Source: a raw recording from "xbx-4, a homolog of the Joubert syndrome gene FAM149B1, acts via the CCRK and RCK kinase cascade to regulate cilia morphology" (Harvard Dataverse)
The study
The authors study XBX-4, the worm homolog of the Joubert syndrome protein FAM149B1, in sensory cilia. They film GFP-tagged XBX-4 in live wild-type worms and dyf-18 mutants (DYF-18 is the worm CCRK kinase), in amphid and AWA cilia of the head and phasmid cilia of the tail.

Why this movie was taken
It is one of many recordings made for kymographs and particle velocity measurements. The deposit includes recordings the authors used and ones they filed as not moving or discarded; which group this one belongs to is not stated. It shows a wild-type tail. Grey is GFP::XBX-4, expressed from the xbx-4 promoter (promoter and tag order inferred from the file name). Dendrites and tissue autofluorescence may also appear; no structure is labelled. Single plane, one channel (488 nm), 298 frames about 0.301 s apart, 0 to 89.3 s; 0.133 µm per pixel, field about 68 µm wide. No stimulus is recorded; age, immobilisation and orientation are unknown. Smoothing, fixed contrast and gamma 0.5 were applied, so the brightest spots may clip. There was no bleach, drift or focus correction.

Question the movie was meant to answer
Where is GFP::XBX-4 in wild-type phasmid cilia, and does any of the signal move along them over time, and if so in which direction and how fast?

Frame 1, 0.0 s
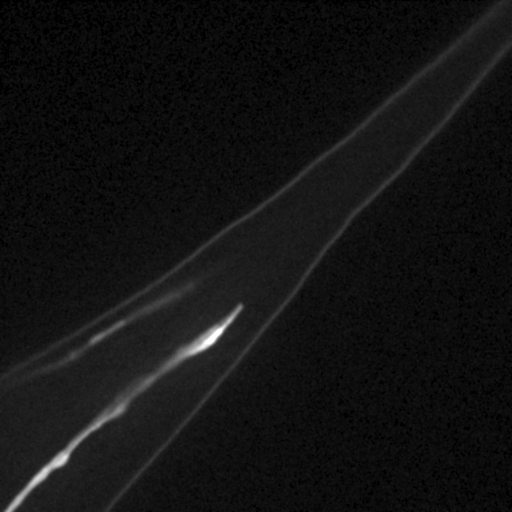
Phasmids are paired sensory organs in the worm's tail. On each side, the PHA and PHB neurons send dendrites backward, and each dendrite ends in a cilium that samples the environment through a pore formed by glia. Ciliary proteins are made in the cell body and travel down the dendrite to the ciliary base. In other studies, intraflagellar transport (IFT) then carries cargo outward on kinesin-II and OSM-3 at about 0.7 to 1.3 µm/s and back on dynein (PMC3112216). CCRK-family kinases such as DYF-18 help control cilium length and shape (PMC9391949). The recording asks whether XBX-4 rides such carriers or stays in place, and 0.3 s sampling is fast enough to follow IFT-like speeds.

At the start, GFP::XBX-4 is not confined to the cilium. It fills a long process, probably bundled PHA and PHB dendrites, running toward the tapering tail. It is strongest in a swelling 5 to 6 µm long near the posterior end, beyond which a thin segment extends about 4 µm. The periciliary compartment of these neurons is only about 1 µm long (PMC11043347), so I read most of the swelling as proximal cilium, perhaps with the ciliary base at its front, but no marker fixes the boundary. The dimmer process alongside is probably the opposite phasmid, partly out of focus, and cuticle autofluorescence likely outlines the tail. One frame cannot show whether any XBX-4 is moving.

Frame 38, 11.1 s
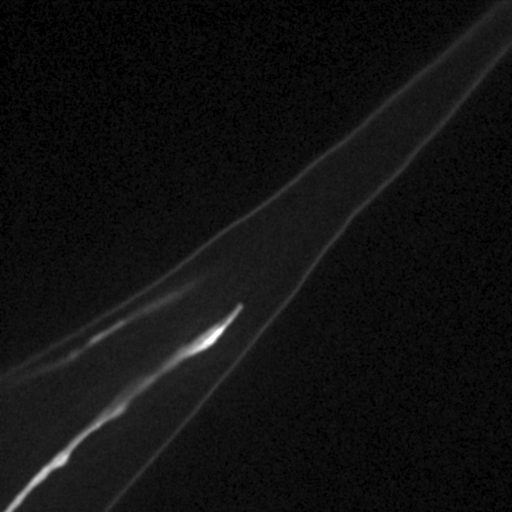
GFP::XBX-4 keeps the same distribution for these 11 s: the reservoir in the posterior swelling, the thin segment beyond it and the dendrite all hold their shape and nearly their relative brightness. All of them fade by roughly a tenth, and so does the cuticle's autofluorescence, so this is light bleaching and not XBX-4 leaving. The local dendritic thickenings also stay put, so they are not packets travelling at IFT-like speeds. They are probably varicosities or places where neighbouring dendrites separate or overlap, although slowly exchanging pools of protein would look the same. The tail holds still too, so body movement is not hiding any large shift.

A steady pattern does not mean the molecules are stationary. At about 1 µm/s, a particle would cross the thin segment in roughly 4 s, and balanced entry and exit would leave the average unchanged. Small trains could also be lost against the bright swelling or a diffusing pool. Even at 0.3 s spacing I see no particle that makes a steady run along the segment, so transport is not shown, though faint trains are not excluded.

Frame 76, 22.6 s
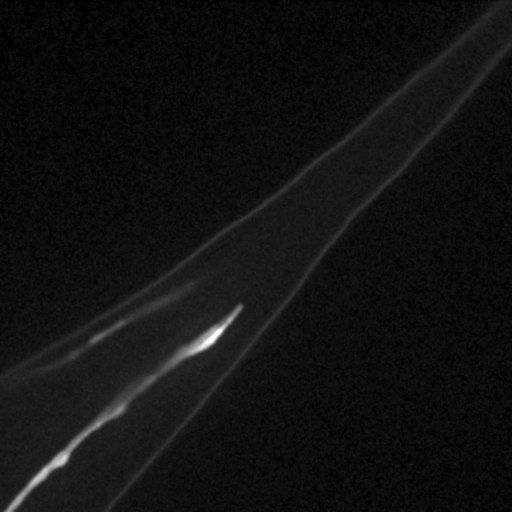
The XBX-4 pool keeps a steady distribution: the posterior swelling stays brightest, the thin segment keeps its length, and no particle makes a steady run along it. The shared fading continues, with the thin segment now about 14% below its starting brightness and the cuticle down by about as much, so bleaching explains it. The dendritic thickenings have now held position for over 22 s, which strengthens the reading of them as fixed varicosities or overlaps. Even a packet creeping at 0.1 µm/s would have shifted about 1 µm in this interval.

The lasting contrast between swelling and thin segment need not mean that XBX-4 is anchored. A freely diffusing protein would probably even out over 4 µm within seconds, yet a wider compartment, or several ciliary endings overlapping, would still look brighter because it holds more protein in the light path. Retention would look the same, and clipping may hide small changes there. Sampling at 0.3 s would link IFT-speed particles if they stood out, so any trains here are faint or absent.

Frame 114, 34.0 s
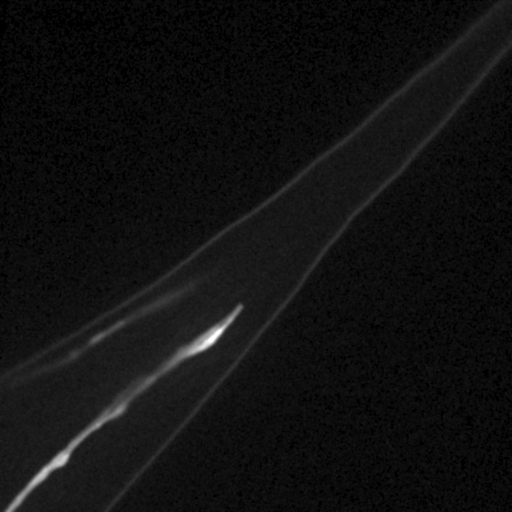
The wild-type phasmid ending keeps its XBX-4 distribution through 34 s: the posterior swelling, thin segment and dendritic thickenings keep their places, and no moving particle can be identified. The end of the labelled thin segment also holds its position, so there is no sign of the cilium growing or shortening, although GFP::XBX-4 may not mark the true ciliary tip.

At the fast end of the IFT range, a train could cross this segment three or four times in the interval, so any cargo flow must be nearly balanced or too small to alter the pool visibly. The labelled structures are fading, however: the swelling has lost about 12% and the thin segment about 21% since the start. Autofluorescence of the cuticle has lost about 22% over the same time, so bleaching accounts for this without any exit of XBX-4, and the clipped core makes the swelling's loss look smaller than it is. Fresh protein has not visibly replaced what was bleached. Retained XBX-4, a diffusing pool and weak two-way transport all remain possible.

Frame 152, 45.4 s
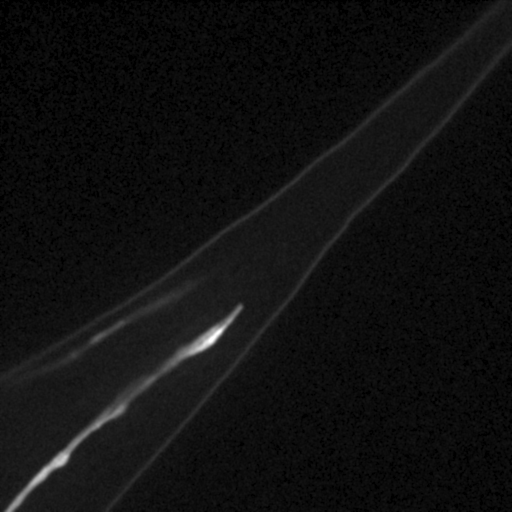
Wild-type phasmid XBX-4 stays in the same distribution through 45 s. The posterior swelling, the thin segment beyond it and the dendritic thickenings hold position, and no particle can be followed between them. The gradual dimming continues in every labelled structure: since the start the thin segment has lost about 29%, as has the cuticle's autofluorescence, so bleaching is the main cause. The brightest part of the fainter neighbouring process has lost more, nearly 40%, so it is probably also drifting slowly out of focus. Nothing brightens further along to suggest protein moving there.

The thin segment's fixed end raises a question about where XBX-4 stops. In other work, phasmid cilia are roughly 7.5 to 8 µm long (PMC4749664, PMC11043347), longer than this labelled 4 µm. The simplest reading is that the cilium begins inside the swelling, which at 5 to 6 µm is much longer than a periciliary compartment. Alternatively, XBX-4 may be scarce in the distal part, or the tip may tilt out of focus. Without a ciliary marker these cannot be separated, and transport remains unresolved.

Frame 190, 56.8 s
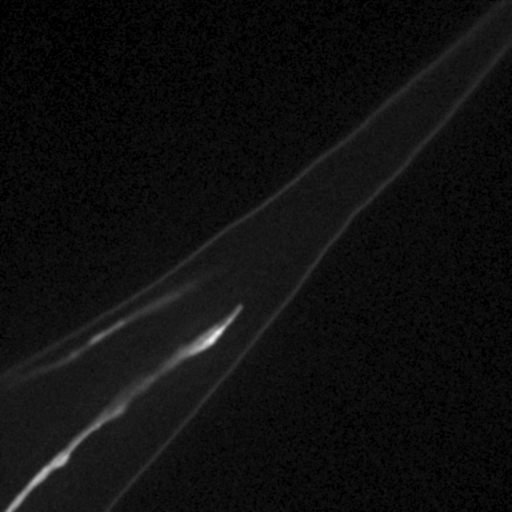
The wild-type phasmid keeps its XBX-4 distribution, but the worm's tail abruptly changes depth or tilt between 52.4 and 52.7 s, within a single 0.3 s frame, probably a small twitch. In that step the swelling, the thin segment and the dendrite just in front of the swelling lose about a fifth of their signal, while the neighbouring process gains a quarter to a half and the most anterior stretch of the main dendrite gains nearly a fifth. Protein cannot move between neurons that fast, and the cuticle's brightness does not change, so the two processes have shifted through the focal plane in opposite senses. This supports the neighbour lying at another depth, as the opposite phasmid would. The neighbour's sudden recovery shows that part of its earlier dimming was focus; the rest was bleaching shared with the cuticle.

The thin segment dims but ends at the same place, so the labelled part of the cilium shows no growth or shortening. No particle can be followed along it or out of the swelling. The persistent pool still fits retention or balanced exchange, and small brightness changes are now harder to read as transport.

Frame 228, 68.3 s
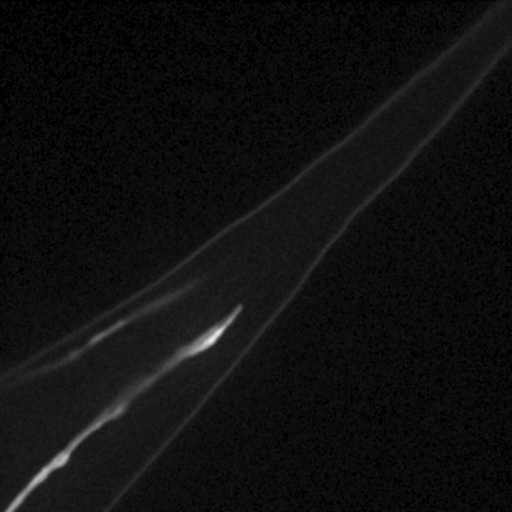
The wild-type phasmid holds the same XBX-4 distribution through 68 s. The posterior swelling remains the main pool, the thin segment ends where it did, and no particle can be followed along it, so the labelled part of the cilium neither grows nor shortens. The tail stays at the depth it took at 52.7 s and does not return. After that step the neighbouring process dims again by roughly a tenth, while the main ending and the cuticle fade by a few percent. A loss shared by both processes and by unlabelled cuticle fits light bleaching, perhaps with slight focal drift of the neighbour, and does not show XBX-4 redistributing.

The dendritic thickenings have now stayed in place for over a minute, each within about 0.05 µm. As bodies they therefore move slower than roughly 0.001 µm/s, which argues for fixed anatomy over even slowly carried packets. That limit does not apply to XBX-4 molecules passing through them, and transport within the cilium remains unresolved.

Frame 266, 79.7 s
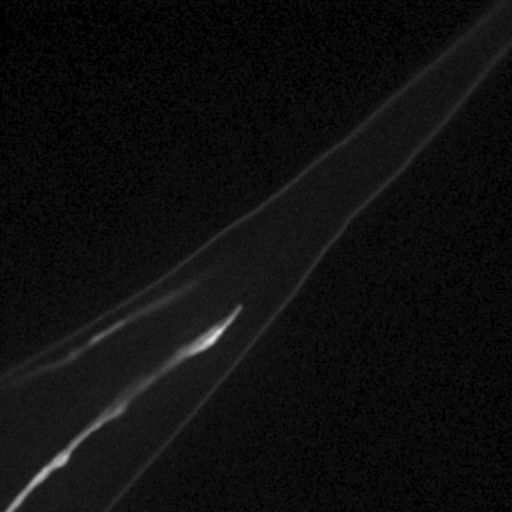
Wild-type phasmid XBX-4 keeps its distribution through 80 s. The posterior swelling remains the main pool, the thin segment ends where it did, the dendritic thickenings stay put, and no particle can be followed. The faint far end of the neighbouring process is slightly weaker than at 68 s, in step with slow fading of the cuticle and the swelling, so I read it as bleaching and not as XBX-4 leaving.

The swelling also keeps its internal pattern, with a brightest streak along one side and a dimmer shoulder beside it. In other work, the PHA and PHB cilia lie as a pair in one phasmid, so these could be two neighbouring endings that differ in depth or XBX-4 content, with their thin segments overlapping. One irregular periciliary compartment would look similar. If two cilia do overlap, their summed signal would make a weak train in either one harder to detect, so the absence of visible particles remains weak evidence against faint trains.

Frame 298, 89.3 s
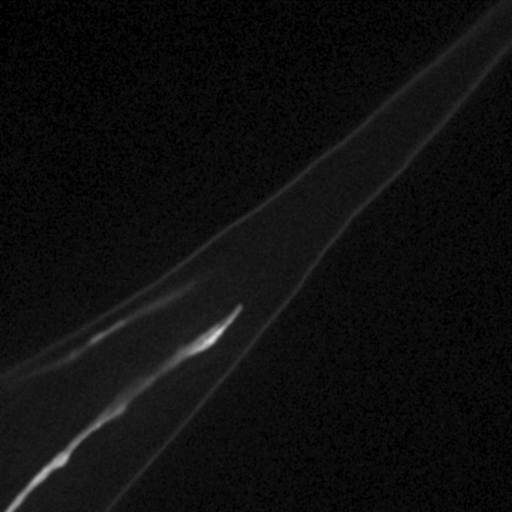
Wild-type phasmid XBX-4 ends the recording in the distribution it began with, but dimmer. The swelling and thin segment both retain about 55 to 60% of their starting signal, after gradual bleaching and the sudden focal step at 52.7 s, and they fade by nearly the same fraction along their whole length. Cuticle autofluorescence also falls to about 60%. The thin segment keeps its length, the dendritic thickenings have stayed put for 89 s, and the neighbouring process still reaches as far back as before.

The swelling and thin segment together span roughly 9 to 10 µm, enough to contain a whole phasmid cilium of about 8 µm and its 1 µm periciliary compartment (PMC11043347). The brightest XBX-4 could therefore lie within the proximal cilium rather than at its base, and the thin segment need not be the entire cilium. A ciliary or transition-zone marker would decide this.

Following signal along the ending through every 0.3 s frame shows no preferred speed in either direction. In the thin segment, trains at about 1 µm/s carrying 8% of the local signal and starting every 2 s or so would have stood out; trains of 2 to 4% would not. Retention, diffusion and weak balanced IFT all remain possible, and photobleaching recovery would test exchange.

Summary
Phasmid neurons PHA and PHB send dendrites backward to sensory cilia in the tail. In other work, IFT motors carry cargo along such cilia at about 1 µm/s. Here GFP::XBX-4 fills a long process, probably bundled dendrites, and is strongest in a posterior swelling 5 to 6 µm long. A thin segment of about 4 µm extends beyond it, probably the outer part of the cilium. A fainter process alongside is probably the opposite phasmid at another depth.

From 0 to 89.3 s, the swelling, the thin segment's end and the dendritic thickenings keep their places, the thickenings within about 0.05 µm. The labelled cilium therefore shows no growth or shortening, and the thickenings behave as fixed anatomy. Everything labelled fades from the start, along with the cuticle's autofluorescence, so this is mainly bleaching. Between 52.4 and 52.7 s the tail abruptly changes depth or tilt: the swelling and thin segment lose about a fifth of their signal in one frame while the neighbouring process gains a quarter to a half, and the change persists. By the end the swelling and thin segment retain about 55 to 60% of their starting signal, in nearly equal proportion, so XBX-4 has not redistributed between them. The pattern is steady, which could reflect retention or balanced exchange.

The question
The movie answers this partly. Location is fairly clear: every frame from 0.0 to 89.3 s shows XBX-4 concentrated in the posterior swelling, with less in the thin segment and in the dendrite. Without a marker, the swelling could be periciliary dendrite, proximal cilium or both, but its length exceeds the roughly 1 µm periciliary compartment of these neurons (PMC11043347), which favours mostly proximal cilium.

No directional movement is detected, so I can give no direction or speed. Following the signal through every 0.3 s frame shows no steady tracks in either direction. In the thin segment, trains at about 1 µm/s carrying roughly 8% of the local signal every 2 s or so would have been seen, whereas trains of 2 to 4% could be missed. In the swelling's core, clipping weakens this test until about 52 s. Prominent XBX-4 trains are therefore unlikely here, but the recording does not prove that XBX-4 is immobile.

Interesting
1. The swelling holds a bright streak beside a dimmer shoulder at both 0 and 89.3 s. PHA and PHB endings may lie side by side with different XBX-4 content or depth, or one periciliary compartment may be irregular. Confidence is low. Cell-specific labels with a transition-zone marker and z-stacks would distinguish these.

2. The labelled thin segment, about 4 µm, is shorter than the 7.5 to 8 µm phasmid cilium known from other work (PMC4749664, PMC11043347), but swelling and thin segment together span 9 to 10 µm. The cilium may therefore start inside the swelling, with XBX-4 richest in its proximal part; otherwise XBX-4 may be scarce in the distal segment or the tip may leave focus. The stable end is clear, but its meaning is uncertain. Co-imaging IFT and tubulin markers would show whether the labelled end is the ciliary tip.

3. XBX-4 is abundant throughout the dendrite, so it is not tightly restricted to the cilium. It may be a soluble pool with only a fraction entering, or overexpression may cause overflow. Dendritic presence is fairly certain if the process is neuronal; the cause is unknown. Endogenous tagging and photobleaching of the dendrite, swelling and thin segment would test this.

